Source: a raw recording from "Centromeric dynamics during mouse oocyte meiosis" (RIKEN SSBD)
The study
Confocal time-lapses of mouse oocytes in meiosis, made to follow SUMO, PIAS ligases, Sgo2 and PP2A at centromeres, and centromeric cohesion.

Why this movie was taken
It is one of several recordings of oocytes expressing a tagged PIAS ligase (PIAS4 or PIAS1), and was not chosen for what it shows. Left panel: fluorescence, a maximum projection of 17 planes 1.5 µm apart; green is mEGFP-PIAS4, magenta is not named and is probably H2B-mCherry (chromosomes). Right panel: transmitted light, middle plane only. 0.166 µm per pixel, field 43 µm. 220 frames, about 3.03 min apart, 0 to 663.3 min. No drug or other treatment is mentioned, the strain is not given, and the stage at the first frame is not recorded. Jumps of the whole field are probably the microscope re-centring. Images are smoothed (gamma 0.8) with one fixed contrast per channel, so a weak channel may show mostly background; bleaching is uncorrected. The projection flattens depth, so overlapping signals need not be at the same place.
Question the movie was meant to answer (inferred): where is PIAS4 in the oocyte relative to the chromosomes, and does its distribution or level change over the recording?

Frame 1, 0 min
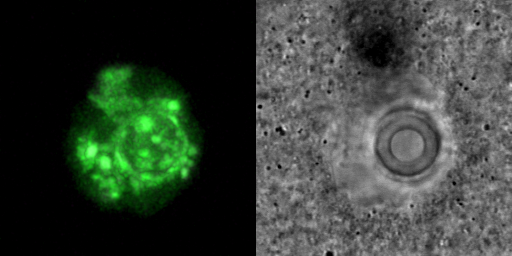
This is a mouse oocyte still in prophase I, with its large nucleus, the germinal vesicle, intact. In transmitted light, a smooth nuclear area about 24 µm wide interrupts the granular cytoplasm and holds one round nucleolus, whose paler core is probably a vacuole. In oocytes generally, high cAMP keeps Cdk1 inactive. Once that block lifts, the envelope breaks down, the chromosomes condense, a spindle assembles, and homologues separate into oocyte and polar body while centromeric cohesion, protected by Sgo2 and PP2A, holds sister chromatids together.

PIAS4 is a SUMO E3 ligase whose SAP domain can bind AT-rich DNA, a feature of mouse pericentromeric satellites. Here mEGFP-PIAS4 is concentrated in the nucleus, with the cytoplasm almost dark. A dim nucleoplasmic pool surrounds brighter chromatin patches, compact foci and a rim around the nucleolus. The presumed histone signal, weak but patterned, marks the same patches, rim and brightest foci while nearly missing the nucleoplasmic pool, so PIAS4 does follow chromatin. The histone-dense foci are probably chromocentres, and the rim suggests chromatin wrapped at least partly around the nucleolus, as in fully grown oocytes. Foci overlying the nucleolus may sit on its upper or lower surface, since depth is flattened. The recording can show whether PIAS4 stays with the chromosomes or disperses if meiosis resumes.

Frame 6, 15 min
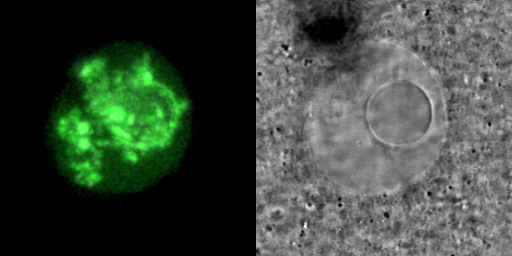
The oocyte is still in prophase I: the germinal vesicle, about 24–25 µm across, is intact, its envelope still separating smooth nucleoplasm from granular cytoplasm and retaining the diffuse mEGFP-PIAS4 pool.

PIAS4 also stays concentrated on the same kinds of chromatin structures. The large focus and elongated patch beside the nucleolus can be followed, while foci shift and their outlying clusters change outline. Much of this is probably the nucleus rolling and deforming, perhaps helped by the actin-driven cytoplasmic agitation known in other mouse oocytes, rather than condensation or new PIAS4 recruitment. The brightest foci look paler at times because dense histone signal coincides with PIAS4 there, as expected of chromocentres.

The nucleolus persists at about 11 µm, but its presumed vacuole is no longer visible from 6 min. The vacuole may have emptied or moved out of the plane; changing edge contrast shows that focus shifted, so its disappearance alone does not show nucleolar disassembly.

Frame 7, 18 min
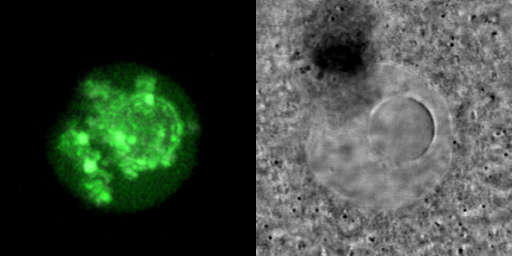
The oocyte remains in prophase I arrest. The envelope still confines mEGFP-PIAS4 to a nucleus about 25 µm across, and the nucleolus is still 11 µm wide, so PIAS4 has not begun dispersing.

The chromatin carrying PIAS4 is rearranging. Two bright, presumed chromocentres away from the nucleolus go from about 2.5 to nearly 5 µm apart in projection, while the focus above the nucleolus comes to lie over its rim and the elongated patch merges visually with the large focus. Rolling can produce such changes when foci lie at different depths; independent chromatin movement, perhaps driven by cytoplasmic forces acting through the envelope, could contribute. The flattened view cannot separate the two, nor show real fusion. PIAS4 apparently travels with these structures. One outlying patch beside the nucleolus dims to a greyish trace, perhaps because it moved out of the imaged depth rather than losing PIAS4.

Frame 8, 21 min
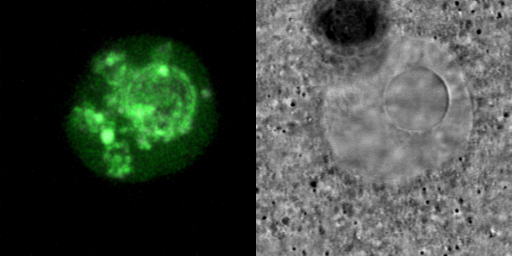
The oocyte is still in prophase I, with the germinal vesicle outline and the 11 µm nucleolus intact, but PIAS4 is starting to leave. mEGFP-PIAS4 falls by roughly a fifth relative to histone across the chromatin, and the diffuse nuclear pool dips, while the histone signal does not, so neither depth nor general bleaching explains it well. The cytoplasm begins to rise just above black. The envelope is therefore probably beginning to leak, although no gap is visible; the nucleus shifts mainly with the whole field, probably from re-centring.

Chromatin movement inside it partly reverses. The two presumed chromocentres away from the nucleolus come back from nearly 5 to about 3.3 µm apart in projection. The larger holds its place relative to the nucleolus while the other moves about 1.5 µm toward it. This back-and-forth favours passive jostling or rolling over directed separation, though rotation about an axis near the larger focus could look the same.

Both foci still carry strong PIAS4. The greyish outlying patch beside the nucleolus regains histone and PIAS4 signal together, so chromatin there did shift in depth. Foci beside and over the nucleolus now blend into one patch, which may be overlap rather than fusion.

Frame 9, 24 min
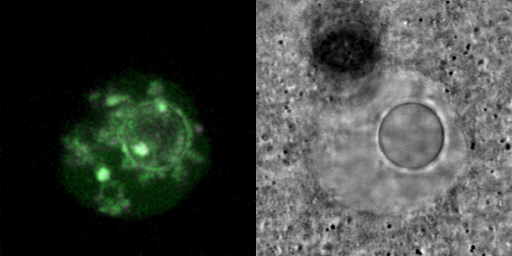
The oocyte is losing PIAS4 from its nucleus into the cytoplasm while the nucleus, about 25 µm across, and its 11 µm nucleolus still look intact. Since 21 min mEGFP-PIAS4 falls by nearly 40% on chromatin and by about 30% in the diffuse nuclear pool, while the histone signal on the same chromatin holds steady. Over the same interval the cytoplasm becomes faintly but measurably brighter. Loss from inside with gain outside points to an envelope already leaky to proteins, before its outline dissolves; a change of depth would have dimmed histone too.

Chromatin and pool drop together, as expected if PIAS4 exchanges quickly between them. The large focus away from the nucleolus stays brightest and in place relative to it, perhaps because dense pericentromeric DNA holds more PIAS4. Its smaller neighbour is no longer distinct. The blended patch over the nucleolus resolves into a compact focus, which favours overlap over fusion. PIAS4 now traces the nucleolar rim as a thin, nearly continuous line. Patches look greyer because PIAS4 has fallen relative to histone, most strongly in an outlying patch beside the nucleolus.

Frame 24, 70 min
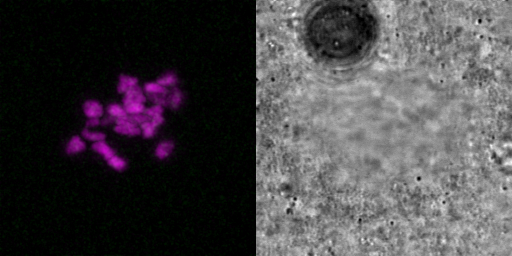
The oocyte has resumed meiosis: its germinal vesicle breaks down, and the chromosomes condense toward prometaphase I. PIAS4 empties from the nucleus early. By 27 min total nuclear mEGFP-PIAS4 is down to about a tenth, while the outline and an 11 µm nucleolus remain. By 30 min only a trace is left and the nucleolus has shrunk to about 8 µm; by 39 min nucleolus and clear nuclear outline are gone, leaving a granule-poor region.

The cytoplasm brightens as the nucleus empties, then levels off, so PIAS4 escapes through a leaky envelope and dilutes. Chromatin and free pool fell together, so dilution of a rapidly exchanging pool could explain most of the loss; Cdk1-driven release or degradation could contribute. Loss is incomplete: from 33 min a faint PIAS4 signal, roughly 5% of its former level, lies along the condensing chromosomes, strongest where they are densest.

The presumed histone signal shows threads around the nucleolus at 30 min drawing inward by 39 min, then thickening and brightening into separate bodies, probably bivalents. By 70 min these form a looser, uneven cluster about 20 µm across, perhaps pushed by unlabelled spindle microtubules. Centromeres are unlabelled, so PIAS4 there cannot be singled out.

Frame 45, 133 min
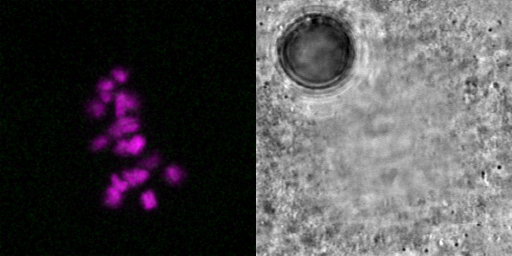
The oocyte is in prometaphase I, and its chromosomes are probably being sorted into a belt around the unlabelled, growing spindle. The cluster first loosens: by 91 min several bodies, probably bivalents, lie well apart from the rest. By 103 min most have formed a column about 24 µm long, and change then slows. One outlier closes from about 6 to 2 µm from the column by 121 min, which suggests active congression, while another stays well outside it, so alignment is incomplete.

In the middle of the column, from 103 min, several bodies stretch across its long axis. This is what bivalents pulled along a crosswise spindle would look like, with the belt viewed edge-on, though rotation of the whole array could contribute. The granule-poor zone around them probably contains the spindle. The dark sphere beside it is probably an injected oil droplet, not a returning nucleolus.

A faint mEGFP-PIAS4 signal still marks most of the chromosomes, but it weakens by about a quarter from 70 to 133 min while histone does not and the cytoplasmic pool edges up. Chromosomes therefore seem to be slowly losing a residual bound pool. Homologues have not visibly separated.

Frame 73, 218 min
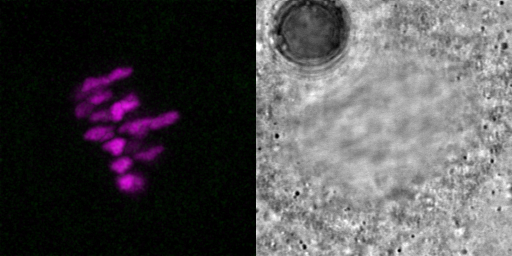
The oocyte is still in prometaphase I, but its spindle is now pulling many bivalents into line. Bodies that were mostly compact at 133 min become slender, nearly parallel rods, first mid-column by 176 min, then toward its end near the oil droplet by 203 min. Homologous kinetochores probably face opposite poles, with chiasmata and arm cohesion resisting the pull; kinetochores are unlabelled, so correct attachment is unproven. The granule-poor zone gains faint striations parallel to the rods, strengthening the earlier crosswise-spindle reading.

Congression proceeds unevenly. A group lying off the column through 176 min joins its far end by 191 min, when the array is about 11 µm wide. The array then broadens to about 16 µm by 218 min as bivalents spread along the spindle axis. Oscillation, continuing attachment correction or rotation could explain this; the longest rods may be overlapping bivalents.

No two separating chromosome sets appear, so this is not anaphase. The residual mEGFP-PIAS4 on chromosomes roughly halves over the interval, to about 2% of its germinal-vesicle level, even as tension probably rises; the movie cannot link the two.

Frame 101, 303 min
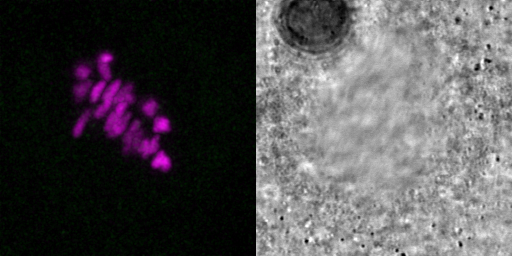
The oocyte is still in prometaphase I, and its bivalents crowd toward the spindle equator without staying aligned. The broad array of 218 min tightens from about 16 to 8–9 µm wide by 276 min, then loosens to about 14 µm by 303 min, with two compact bivalents on one side and a rod on the other. Some kinetochores are probably still detaching and reattaching, as error correction does in other mouse oocytes, although oscillation or a change in viewing angle could contribute.

The spindle also appears to rotate within the cytoplasm. The column turns by roughly 25–30° and its crosswise rods and the faint striations turn the same way, while the oil droplet keeps nearly the same bearing from the array. This shared turn further supports the crosswise-spindle reading.

The longest rods are gone by 233 min, which suits overlapping bivalents. Two sets never form, so homologues probably remain linked, with the spindle checkpoint presumably restraining APC/C. mEGFP-PIAS4 on chromosomes holds at a very low level, barely above the cytoplasm around them, so its slow decline has levelled off.

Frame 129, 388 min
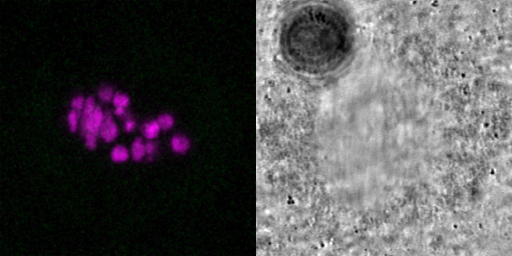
The oocyte remains in prometaphase I, with a spindle that keeps turning and bivalents that still do not hold alignment. The column turns by roughly another 30°, with the crosswise rods and faint striations turning the same way, while the oil droplet barely changes bearing, so the spindle is probably rotating within the cytoplasm rather than the whole oocyte rolling.

Bivalents first gather into a narrower belt, about 10 µm wide by 330 min, then disperse from 345 min. One two-lobed body stands well off the column at 373 min and may have moved back by 388 min. By then, elongated rods persist in the half nearer the droplet, whereas the other half holds scattered, mostly rounded bodies. Uneven kinetochore tension or renewed error correction could explain this; spindle tilt could too, by presenting some bivalents end-on. One small body may be partly hidden or a lone homologue.

Two coherent sets have not formed, so this is not anaphase. The chromosomes carry their faintest mEGFP-PIAS4 so far, so weak that leakage of histone light could account for it. The cytoplasmic pool, by contrast, has crept up, so the chromosomes are not regaining PIAS4 in step with it.

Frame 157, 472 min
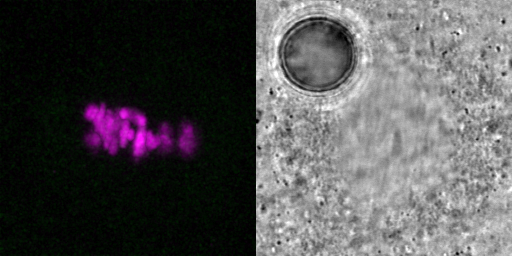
The oocyte remains in prometaphase I, and its spindle loses and then recovers a badly misaligned bivalent. Between about 394 and 403 min one compact body leaves the belt and moves poleward to about 10 µm from its nearest neighbour, at the far edge of the granule-poor zone away from the droplet, probably near a spindle pole. Its kinetochores may have attached mainly toward that pole. By 415 min it is within about 5 µm of its neighbour, then drifts along the belt as it closes, rejoining by about 463 min. The body can be followed from frame to frame. A fast return and slower final approach suit correction of attachments followed by congression.

A small group at the belt's far end stands apart from 415 to 457 min. By 472 min the bivalents form a nearly continuous belt, about 19 µm long and 8–9 µm wide, with spindle-like striations still crossing it. The earlier rotation has largely paused.

Two sets have not formed, so homologues probably remain linked. mEGFP-PIAS4 on chromosomes strengthens slightly from about 430 min, together with the cytoplasmic pool, and by 472 min it faintly marks the belt again.

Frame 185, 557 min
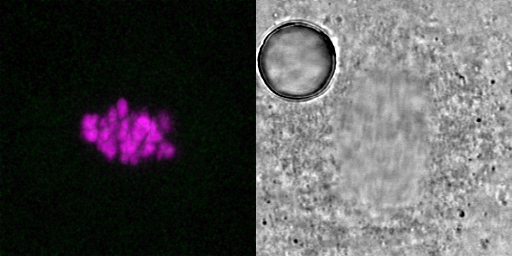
The oocyte is in late prometaphase I, with a spindle that now looks like a compact bipolar barrel. The granule-poor zone narrows from roughly 19 to 15–16 µm across by 530 min while staying about 22–24 µm long. Its faint striations run along that length, with the belt of bivalents across its middle, further supporting the crosswise-spindle reading. Microtubules are probably bundling into firmer kinetochore fibres, although focus also affects how this zone looks.

Bivalents draw closer along the belt, which shortens from about 19 to 16–17 µm by 530 min as the body standing off its end away from the droplet rejoins by 500 min. By 542 min some bodies protrude toward either pole, broadening the belt from about 9 to 12–13 µm, and paired bodies appear at both ends. These could be stretched bivalents or separate neighbours. By 557 min one pair has closed up and the belt is about 11 µm wide, so this was not sustained anaphase separation. Homologues probably remain linked.

PIAS4 is returning weakly to the chromosomes. Its signal there rises by more than half over the interval, against a much smaller gain in histone, and the cytoplasmic pool rises too. Continued synthesis of the fusion followed by rebinding is the likely reason; tighter packing may add to it.

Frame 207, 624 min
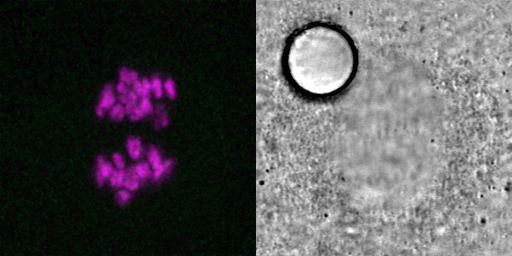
The oocyte enters anaphase I: its belt of bivalents, still single at 615 min, is splitting at 618 min and by 624 min forms two sets about 12 µm apart, centre to centre, with nearly equal histone signal. They part along the granule-poor zone's long axis, which strongly confirms the crosswise-spindle reading.

Before this the belt changes slowly. It stays about 16 µm long as rods align across it and the body standing off one end draws in. One rod protrudes toward a pole from 569 to 612 min, so imperfect alignment did not block anaphase; it could be a stretched bivalent or overlapping neighbours.

This abrupt split suggests APC/C activation, securin and cyclin B1 destruction, then separase cleaving arm Rec8. Centromeric Rec8, protected by Sgo2–PP2A, should keep sister chromatids paired, though neither is visible here. Bodies on the sets' inner edges may be trailing, and equal chromosome numbers are unproven.

mEGFP-PIAS4 on the belt keeps rising, with the cytoplasmic pool, until just before the split, so its weak return precedes anaphase. Both separating sets still carry it. Polar body extrusion is not visible in this field.

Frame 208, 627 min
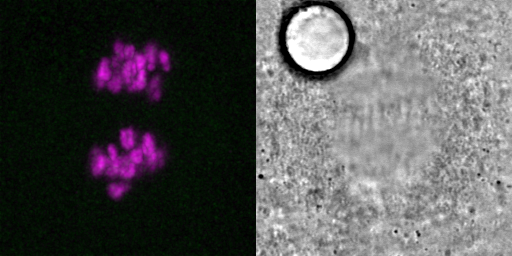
The oocyte is advancing through anaphase I, as spindle forces carry the two chromosome sets farther apart. Their centres go from about 12–13 to 15 µm apart in three minutes, roughly 0.9 µm/min, and the clear gap between their inner edges widens from about 1.5 to 4.5 µm. The trailing bodies noted at 624 min keep pace with their sets. None remains in the gap, which weakens the case for persistent laggards, although equal chromosome numbers are still unproven.

Fine striations along the separation axis now stand out between the sets, probably central-spindle microtubules sliding and pushing outward (anaphase B). Kinetochore-fibre shortening (anaphase A) could also contribute; unlabelled, indistinct poles prevent separating the two.

Several bodies look double, as expected for dyads whose sister arms have loosened while Sgo2–PP2A protects centromeric cohesion, but neighbours may overlap. Weak mEGFP-PIAS4 travels with both chromosome sets, while the midzone holds no more than the cytoplasm beside it.

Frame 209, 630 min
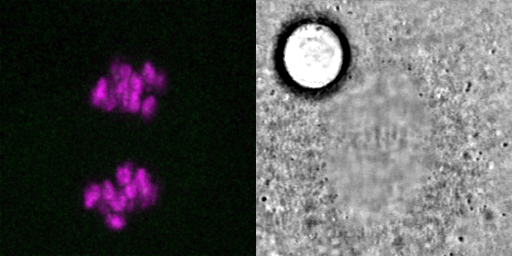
The oocyte continues anaphase I at a nearly undiminished pace. The two chromosome sets go from about 15–15.5 to 17.5–18 µm apart, roughly 0.8–0.9 µm/min, and the chromosome-free gap widens from about 4.5 to 7 µm. The granule-poor spindle zone also lengthens, from roughly 20 to 25 µm, supporting a contribution from anaphase B sliding, although its ends are blurred and focus changed.

The set beside the oil droplet keeps its place relative to it, while the other moves away by nearly the whole added distance. This could reflect asymmetric spindle elongation, or the droplet being carried with the nearer set. Striations between the sets now stand out over a narrower width, perhaps as central-spindle fibres bundle, though focus could explain this.

The trailing dyad keeps pace and the leading one in the far set draws closer to its neighbours, so no chromosome is left in the midzone. Weak mEGFP-PIAS4 remains on both sets and is not enriched between them, and no cleavage furrow is visible in this field.

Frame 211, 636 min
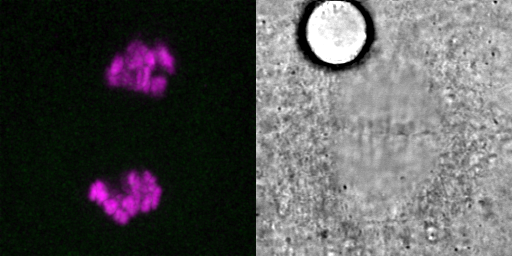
The oocyte continues into later anaphase I, with the two chromosome sets still separating, though more slowly. Their centres go from about 18 to 20 to 21.5 µm apart, roughly 0.6–0.7 µm/min against 0.9 before. The set away from the oil droplet again accounts for most of the movement relative to the droplet. Its trailing dyad has drawn in, leaving a clear gap of about 12 µm.

A dark band now crosses the striations halfway between the sets, spanning much of the granule-poor zone by 633 min. This is probably where antiparallel microtubules overlap, and there, as in other anaphase spindles, crosslinkers and motors bundle and slide them; the sharpest thin line could be partly a scan effect. The band's width weakens my earlier suggestion that the fibres were bundling into a narrower array.

The far set becomes V-shaped, its middle leading, perhaps as kinetochores converge toward a pole. Weak mEGFP-PIAS4 persists on both sets without concentrating at the midzone, and no furrow is visible.

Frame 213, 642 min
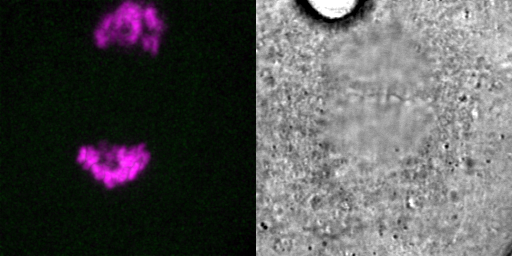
The oocyte is in late anaphase I, and its two chromosome sets are still separating, but more slowly. Their centres go from about 21.5 to 23 µm apart, roughly 0.3 µm/min against 0.6–0.7 before, and the clear gap widens to nearly 15 µm. The set away from the oil droplet still makes most of the movement relative to it. Both sets now lie near the ends of the granule-poor zone, which does not visibly lengthen, so spindle elongation is probably tapering off.

The far set closes from a V into a packed cup whose dyads are harder to resolve, and the near set also has a hollow centre. Dyads probably sit in a ring around each pole axis, viewed partly edge-on.

The midzone narrows to a thin, wavy dark line about 13 µm wide. It moved with the spindle when the field shifted and stayed halfway between the sets, which favours a real overlap zone over a scan effect. No furrow is visible. Weak mEGFP-PIAS4 stays on the packed sets above the cytoplasmic level, with none added at the midzone.

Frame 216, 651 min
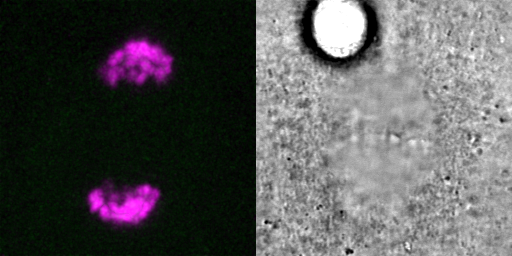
The oocyte is finishing anaphase I: its spindle has almost stopped lengthening while each chromosome set packs more tightly, as expected on approach to telophase I. The sets' centres stay about 23–24 µm apart over nine minutes, under 0.1 µm/min against about 0.3 before, and both hold their positions relative to the oil droplet. Antiparallel sliding has probably run out, or is balanced by resistance at the poles.

The chromosome-free gap still widens slightly, to about 15.5–16.5 µm, mainly because the near set's trailing arm draws in by 651 min, leaving a compact dome. The far set rounds from a pointed cup into a smoother crescent. Dyads still show as separate lobes, so decondensation is not evident.

The midzone line breaks into discrete bright-dark points, still about 13 µm across. These could be compacting microtubule bundles, midbody precursors in other dividing cells, but focus may contribute. No furrow is visible. mEGFP-PIAS4 remains weak on both sets, brightening slightly as they pack, and is no higher at the midzone than in the cytoplasm.

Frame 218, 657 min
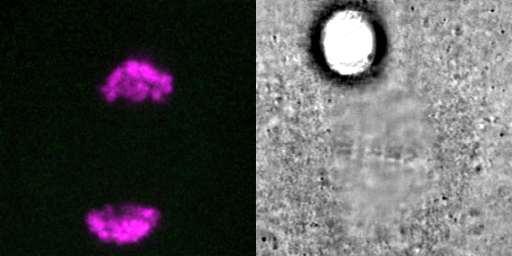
The oocyte holds its late anaphase I or early telophase I configuration, with spindle elongation now essentially stopped. The chromosome sets stay about 24 µm apart with an unchanged axis, so any remaining antiparallel sliding produces no net separation.

Each set still rearranges slightly. The near set flattens by nearly 1 µm along the spindle axis, while dim chromatin fills much of the far set's central notch. Dyads may be packing across the open side, but a tilted ring seen in projection could look the same. Separate lobes remain, with no sign of decondensation or nuclear reassembly.

The midzone keeps its row of dark and pale points, crossed by fine striations and still about 13–15 µm wide. Microtubule bundles therefore probably persist, but the row is not narrowing as an ingressing furrow would make it. The droplet drifts about 1.5 µm sideways relative to the spindle, perhaps through cytoplasmic flow, so it is not a fixed reference. No furrow is visible. Weak mEGFP-PIAS4 persists on both sets and shows no enrichment at the midzone.

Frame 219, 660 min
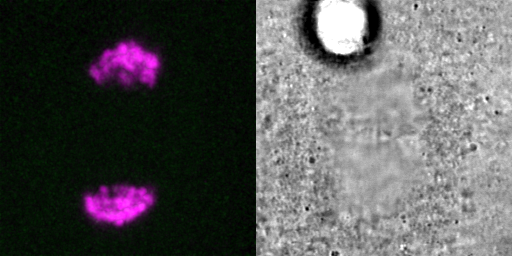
The oocyte remains in late anaphase I or early telophase I, with the spindle holding its length. The chromosome sets stay about 23–24 µm apart, with only a slight turn of their axis, so antiparallel sliding still produces no net separation.

The near set's flattening at 657 min has reversed, so it was probably a small tilt or measurement fluctuation rather than compaction. Chromatin continues to fill the far set's notch, now more brightly, as dyads perhaps crowd across its open side; a tilted ring could still explain this. Lobes persist, with no sign of decondensation.

The midzone's row of points has largely faded, leaving faint striations and a short dark remnant still halfway between the sets. Overlap bundles may be reorganising or losing microtubules, but a focus change is at least as likely. No furrow is visible. Weak mEGFP-PIAS4 stays on both sets, with none concentrated at the midzone.

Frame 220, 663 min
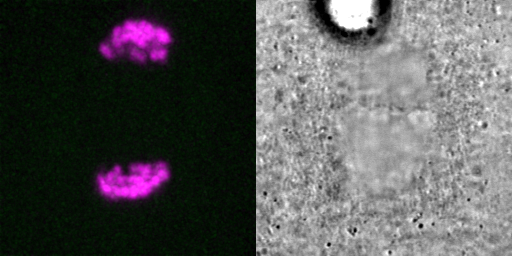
The oocyte ends the recording in late anaphase I or early telophase I, with its spindle at a steady length. The chromosome sets stay about 23.5 µm apart, and the gap between them remains about 16–16.5 µm, so no net antiparallel sliding has resumed.

The midzone's row of dark and pale points is sharp again, about 14 µm across and halfway between the sets. Its fading at 660 min was therefore probably a focus change rather than loss of microtubules, and overlap bundles have likely persisted throughout. They show no narrowing, and no furrow is visible.

The far set tilts slightly and its notch reopens a little, which favours a tilted ring of dyads over progressive filling. Lobes in both sets remain distinct, with no sign of decondensation.

mEGFP-PIAS4 is weak but clear on both sets, at well under a tenth of its germinal-vesicle level, above a cytoplasmic pool that has grown since prometaphase. In this oocyte most PIAS4 left chromatin around germinal vesicle breakdown, a residue faded during prometaphase, and a little returned before and through anaphase I. Neither the midzone nor any resolvable centromere is enriched. Polar body extrusion was not recorded.

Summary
At first the oocyte is in prophase I. Its germinal vesicle concentrates mEGFP-PIAS4 in nucleoplasm, on chromatin patches and foci, and around the nucleolus. PIAS4 starts to fall at 21 min, is down to about a tenth by 27 min, and the cytoplasm brightens as it leaves. The nucleolus shrinks, and by 39 min it and the nuclear outline are gone. Cdk1 activation presumably drives this breakdown.

Chromosomes condense into separate bodies, probably bivalents, by 70 min. A long prometaphase follows: they form a belt from 103 min, stretch into rods across it by 176–203 min, repeatedly scatter and regroup, and make a nearly continuous belt at 472 min. Opposing spindle pulls, resisted by arm cohesion, probably produce this stretching.

At 618 min, nearly 10 h after breakdown, homologues begin to separate in anaphase I, presumably through APC/C and separase. The sets move apart at about 0.7–0.9 µm/min, slow after 636 min, and stop about 23.5 µm apart. They remain compact and lobed at 663 min, with a midzone between them. Polar body extrusion is not seen.

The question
Largely answered for distribution and level, not for centromeres. Before breakdown PIAS4 is nuclear, with a diffuse pool and enrichment on histone-marked chromatin, including probable chromocentres and a perinucleolar rim.

PIAS4 then changes in three steps. It falls steeply from 21 to 30 min. A residue of about 5% stays on the condensing chromosomes and fades to about 2% by 218–388 min. It then rises again from about 430 min, to about 7% by 606–663 min, together with the cytoplasmic pool. It is not enriched at the midzone.

Histone light leaking into the PIAS4 channel would keep a fixed ratio to histone. The ratio instead varies more than fourfold, so only the faintest stretch could be leakage. Bleaching cannot explain a later rise. The percentages are approximate, because of projection and display scaling. No centromere marker was imaged, so a centromeric pool cannot be singled out. Two sibling PIAS4 oocytes show the same nuclear loss, cytoplasmic gain, faint chromosomal residue and late rise. In human cells PIAS4 (PIASγ) directs topoisomerase II to centromeres and is needed for timely anaphase (PMC1762334), so even a weak chromosomal pool could matter.

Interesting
1. PIAS4 leaves while the nuclear outline and nucleolus still look intact (21–27 min), chromatin and nucleoplasm dim together, and the cytoplasm brightens. This suggests that dilution of a rapidly exchanging pool through a leaky envelope explains most of the loss, without requiring regulated release. The timing is sure, the mechanism is not. Test with faster imaging, an inert nuclear dextran, photobleaching recovery before breakdown, and Cdk1 or proteasome inhibition.

2. A residual PIAS4 pool fades from chromosomes while the cytoplasmic pool does not fall, then returns hours before anaphase. Binding to chromosomes may therefore be regulated in prometaphase, and later driven by newly made fusion protein. A sibling oocyte that never enters anaphase also brightens late, so anaphase is not the trigger. Confidence is moderate, since the signal is weak. Test with endogenous PIAS4 staining, an mCherry-only bleed-through control, and translation inhibition.

3. Bivalents lose and regain alignment for hours. One leaves the belt for a probable pole at 394–403 min, comes most of the way back by 415 min and rejoins by about 463 min, and anaphase starts although a rod protruded through 612 min. Mouse oocytes are known to tolerate rare misaligned bivalents (PMC3898714), yet a sibling with a rod and a pole-side body off its plate stays in metaphase to the end. Projection could confuse overlap or tilt with misalignment. Test by tracking kinetochores in 3D with Mad2, with and without Aurora B/C inhibition.

4. A midzone band appears by 633 min and persists, about 14 µm wide, after separation stops, with no visible furrow. Microtubule overlap may outlast sliding while awaiting cytokinesis. The structure is fairly sure, its composition is a guess. Test with labelled PRC1, tubulin and kinesin-5, imaging the whole cortex.

